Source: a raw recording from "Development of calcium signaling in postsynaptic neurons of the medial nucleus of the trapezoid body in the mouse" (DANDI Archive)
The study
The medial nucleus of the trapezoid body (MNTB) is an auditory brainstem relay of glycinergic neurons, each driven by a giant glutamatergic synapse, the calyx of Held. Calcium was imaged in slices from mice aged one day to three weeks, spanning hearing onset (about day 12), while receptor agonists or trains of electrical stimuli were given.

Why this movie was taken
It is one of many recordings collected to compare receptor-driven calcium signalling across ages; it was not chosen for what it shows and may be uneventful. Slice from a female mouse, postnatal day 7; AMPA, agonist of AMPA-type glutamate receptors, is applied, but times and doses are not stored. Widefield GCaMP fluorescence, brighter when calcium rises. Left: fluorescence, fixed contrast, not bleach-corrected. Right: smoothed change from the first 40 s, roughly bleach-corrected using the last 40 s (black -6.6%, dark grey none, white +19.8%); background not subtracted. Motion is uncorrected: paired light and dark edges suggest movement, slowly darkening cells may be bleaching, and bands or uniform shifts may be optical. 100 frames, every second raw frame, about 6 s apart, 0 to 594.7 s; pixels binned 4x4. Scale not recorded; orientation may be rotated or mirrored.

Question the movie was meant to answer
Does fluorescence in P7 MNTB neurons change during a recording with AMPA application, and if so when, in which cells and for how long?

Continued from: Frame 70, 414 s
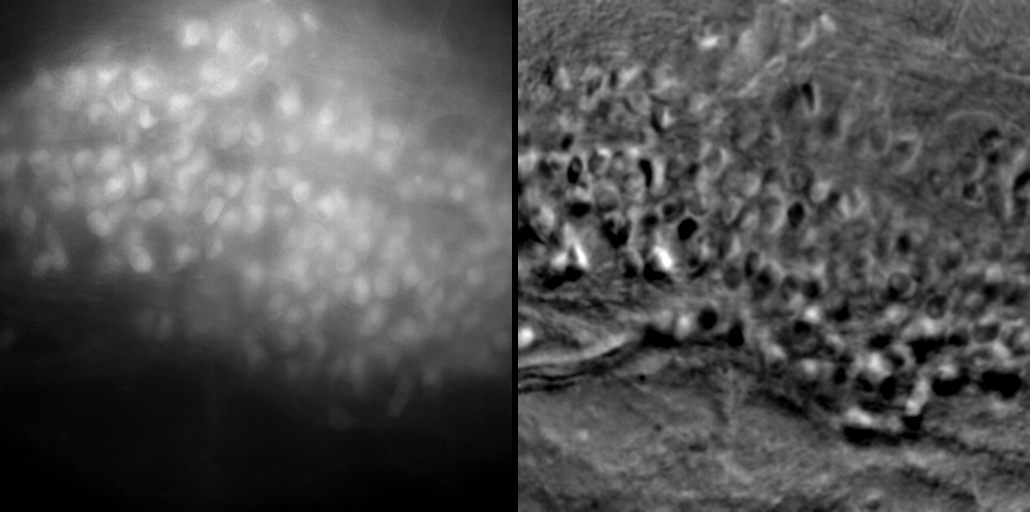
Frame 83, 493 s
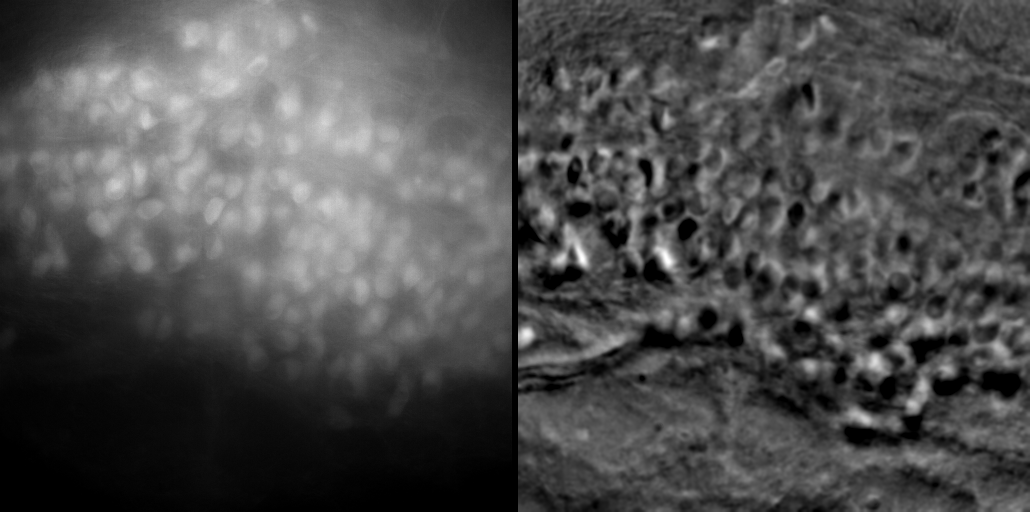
The MNTB neurons show two processes between 414 and 493 s: calcium falls in the cells that had just risen, and about half a dozen others rise in turn. The elongated cell near the margin loses its gain within about 40 s, and the pair of marginal somata fades more slowly, giving the quick rise and slower fall expected when entry stops and extrusion continues. Near 444 s two somata in the upper and middle nucleus brighten by about 3–4% within 24–30 s, and smaller rises follow in the cell-dense part. They never join into one event.

An oval soma within the nucleus also grows lighter, but slowly and steadily from about 440 s, without a step. It is sharply outlined in the fluorescence, so gradual refocusing explains it better than calcium.

Scattered, repeated transients in single neurons could be spontaneous firing, activity promoted by AMPA, or strained calcium control late in a slice recording. The dark-centred somata remain dark, and the bright signal beside the triangular cell narrows, probably through clearance, bleaching and focus loss together.

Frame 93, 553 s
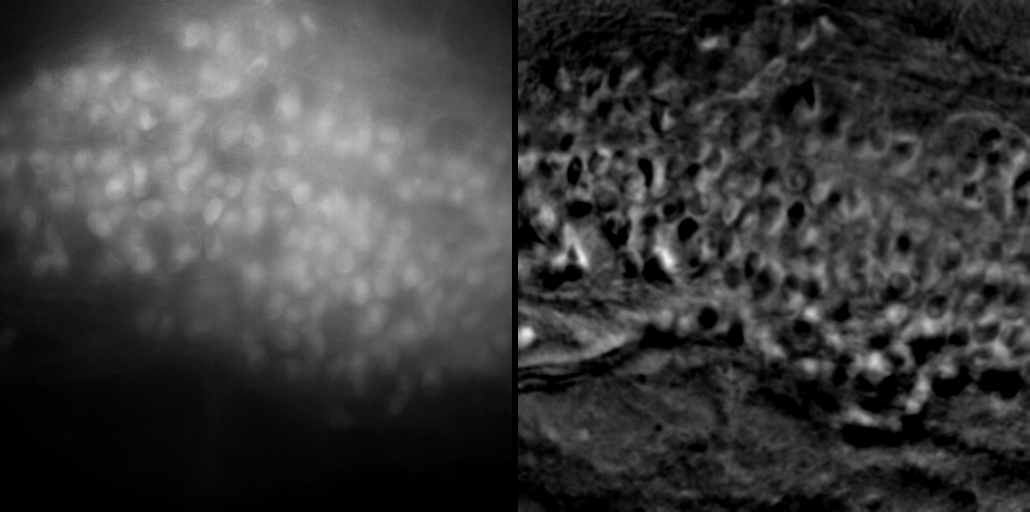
One MNTB soma in the cell-dense part of the nucleus gives a late calcium rise: it begins to brighten just before 493 s, gains about 4% by 523 s, then slowly fades. Otherwise recruitment has almost ended by 553 s, and cells that rose earlier continue to fade. The oval cell keeps getting lighter very gradually, without recruiting neighbours, which suits slow refocusing better than a calcium plateau. The dark-centred cells stay dark.

At 553 s the field dims within one sample, most strongly toward its edges, including the nearly cell-free tissue, while each soma keeps its pattern. That is probably optical, since neurons clearing calcium should dim most where they are crowded.

The bleach correction, tied to the final 40 s, could hide a slow shared rise that lasts to the end. The uncorrected fluorescence keeps falling steadily and shows no brightening either, although bleaching could mask a small one.

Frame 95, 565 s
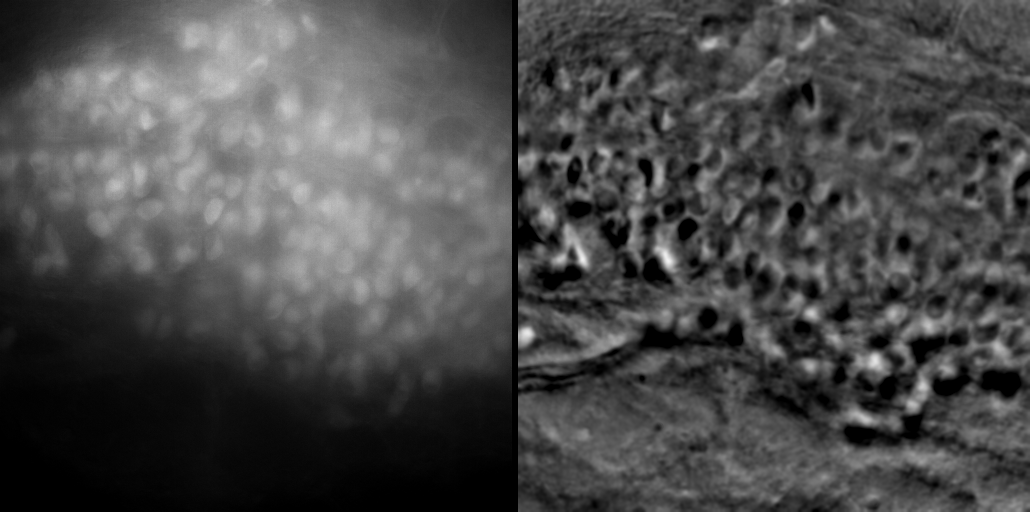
The MNTB neurons show no new calcium response between 553 and 565 s. The field recovers from the dimming at 553 s within one sample and then stays level. The nearly cell-free tissue beyond the margin recovers more clearly than the crowded middle of the nucleus. A dip and recovery shared by tissue with and without labelled neurons supports the optical reading; calcium re-entering neurons should instead fill individual cell bodies.

The somata keep their own patterns through this recovery. The triangular cell and its neighbour hold their light streaks and dark undersides, and none of the cells that rose earlier does so again. The dark-centred somata stay dark as their surroundings lighten, so their loss is local and lasting, probably from displacement, refocusing or bleaching rather than calcium clearance.

The recording has now entered the final 40 s used for bleach correction, so a sustained shared elevation here could be partly subtracted away. An abrupt response in individual cells should still show, and none does.

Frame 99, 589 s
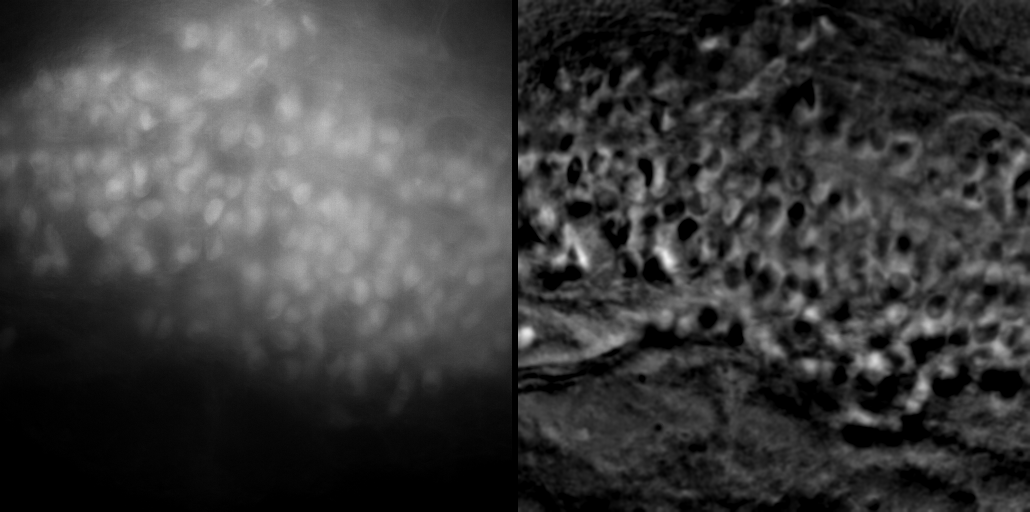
The MNTB neurons show no new calcium response from 565 to 589 s. Individual somata hold their patterns throughout, including the triangular cell, its neighbour and the dark-centred cells. At 589 s the field dims within one sample, most strongly toward its edges and in the nearly cell-free tissue. This repeats the dip at 553 s, so it is probably optical rather than neurons clearing calcium together.

With one sample left, activity has ended as it began, with quiet cells. In between came a weak shared rise near 156 s and two periods of scattered single-cell rises. If AMPA caused them, the smallness of the shared rise needs explaining. In other work, AMPA receptors desensitize profoundly while agonist persists (PMC6754398), so slow wash-in can leave only a small steady current. Here, that current might have brought only some neurons to threshold, with calcium in the rest cleared as it entered. A low dose, poor drug access to these cells or an ineffective application remains possible.

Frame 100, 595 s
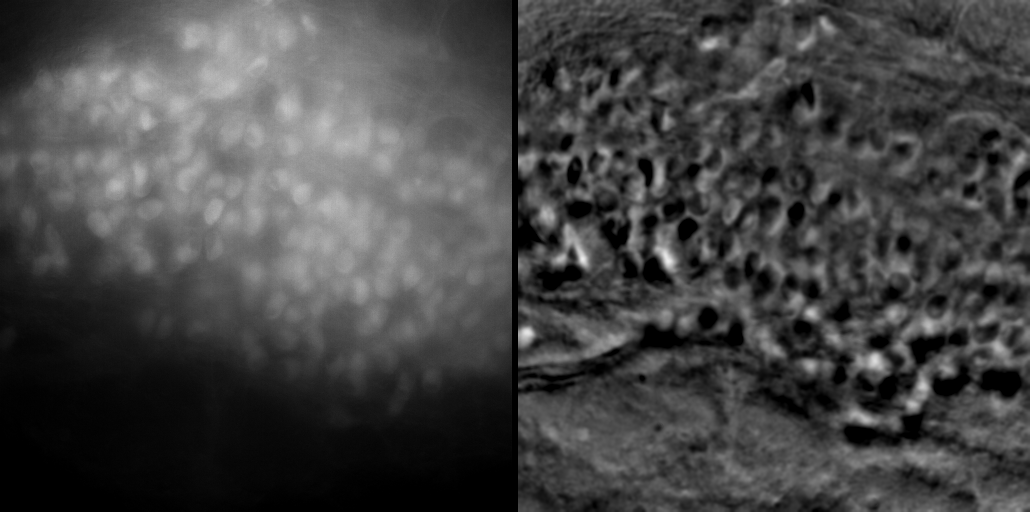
The MNTB neurons end the recording without a new calcium response. Between 589 and 595 s the nearly cell-free tissue lightens most while somata keep their patterns, so the latest dip reverses within one sample, as the one at 553 s did. Neither looks like calcium handling by neurons.

Over the whole movie, the labelled tissue gave one small, diffuse rise peaking near 156 s, at the time when other recordings of this dataset begin to respond to agonist; it is probably the AMPA response, if there was one. Single neurons then rose in two loose groups, at 198–258 s and from 384 s to about 500 s, each cell rising quickly and fading slowly. Before 140 s only the triangular cell stepped up. That contrast suggests that AMPA raised excitability, but scattered timing also suits spontaneous firing or strained calcium control. The oval cell and the dark-centred somata mainly record refocusing, displacement and probably bleaching.

Application times, a vehicle recording, motion correction and a later response to a known effective stimulus would be needed to tell weak AMPA sensitivity from a weak application.

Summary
MNTB principal neurons are glycinergic relay cells. At P7, before hearing onset, other work shows that one dominant input, the calyx of Held, already overshadows the rest (PMC7689866). Its glutamate depolarizes the neuron through AMPA receptors; calcium then enters through voltage-gated channels and possibly calcium-permeable AMPA receptors, and pumps, exchangers and mitochondria clear it. Bath AMPA should engage many of these cells directly.

Here the response was weak and scattered. Apart from a triangular cell that stepped up at 66 s, the neurons were quiet to about 140 s. Labelled tissue then rose diffusely by about 1%, peaking near 156 s and ending by about 190 s. About a dozen somata rose singly between 198 and 258 s, then faded over minutes. A second scattered group rose from 384 s to about 500 s. Each rise took about 12–30 s and reached about 1–7%; some cells lost half of it within a minute, others faded over minutes. The slice drifted and changed focus, mostly before about 300 s, and fluorescence bleached throughout.

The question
Fluorescence does change. The 156 s frame holds the small shared rise, in labelled tissue rather than in distinct somata. The frames at 216–246 s show the rounded cell, the strip beside it, the triangular cell's neighbour and a deeper soma filling. The 414 s frame shows the marginal pair and an elongated cell near their peak. In all, about thirty of some 240 cell bodies gave a quick rise and slower fall; most did not.

Whether AMPA caused this is likely but unproven. The shared rise begins at about 140 s, and five other agonist recordings of this dataset begin larger rises at about 140–155 s, which suggests a common application schedule. Yet this response is much weaker than theirs, and application times and doses are missing. The bleach correction could also hide a slow rise lasting to the end.

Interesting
1. The diffuse rise near 156 s differs from the optical banding: it follows labelled tissue, not straight bands, and scarcely appears in nearly unlabelled tissue. It may report AMPA acting on neuropil, deeper neurons or glia. A solution or illumination artefact is possible. Confidence in an AMPA origin is moderate. Test with vehicle, an AMPA-receptor blocker and confocal imaging.

2. Single-cell rises came in two loose groups after the shared rise, with only one before it. Drift was smooth during them, so calcium is likely (moderate to high confidence). AMPA-raised excitability, spontaneous firing or failing calcium control could drive them, and the cause is uncertain. Test with faster imaging, tetrodotoxin, AMPA-receptor block and a viability dye.

3. The focal plane kept changing, so many sharp somata became lastingly dark-centred and others, such as the oval cell, slowly sharpened. Movement is highly likely; slice relaxation or perfusion is simplest, but agonist-driven swelling is possible (low confidence, since drift began before 140 s). Test with z-stacks and a calcium-insensitive marker.

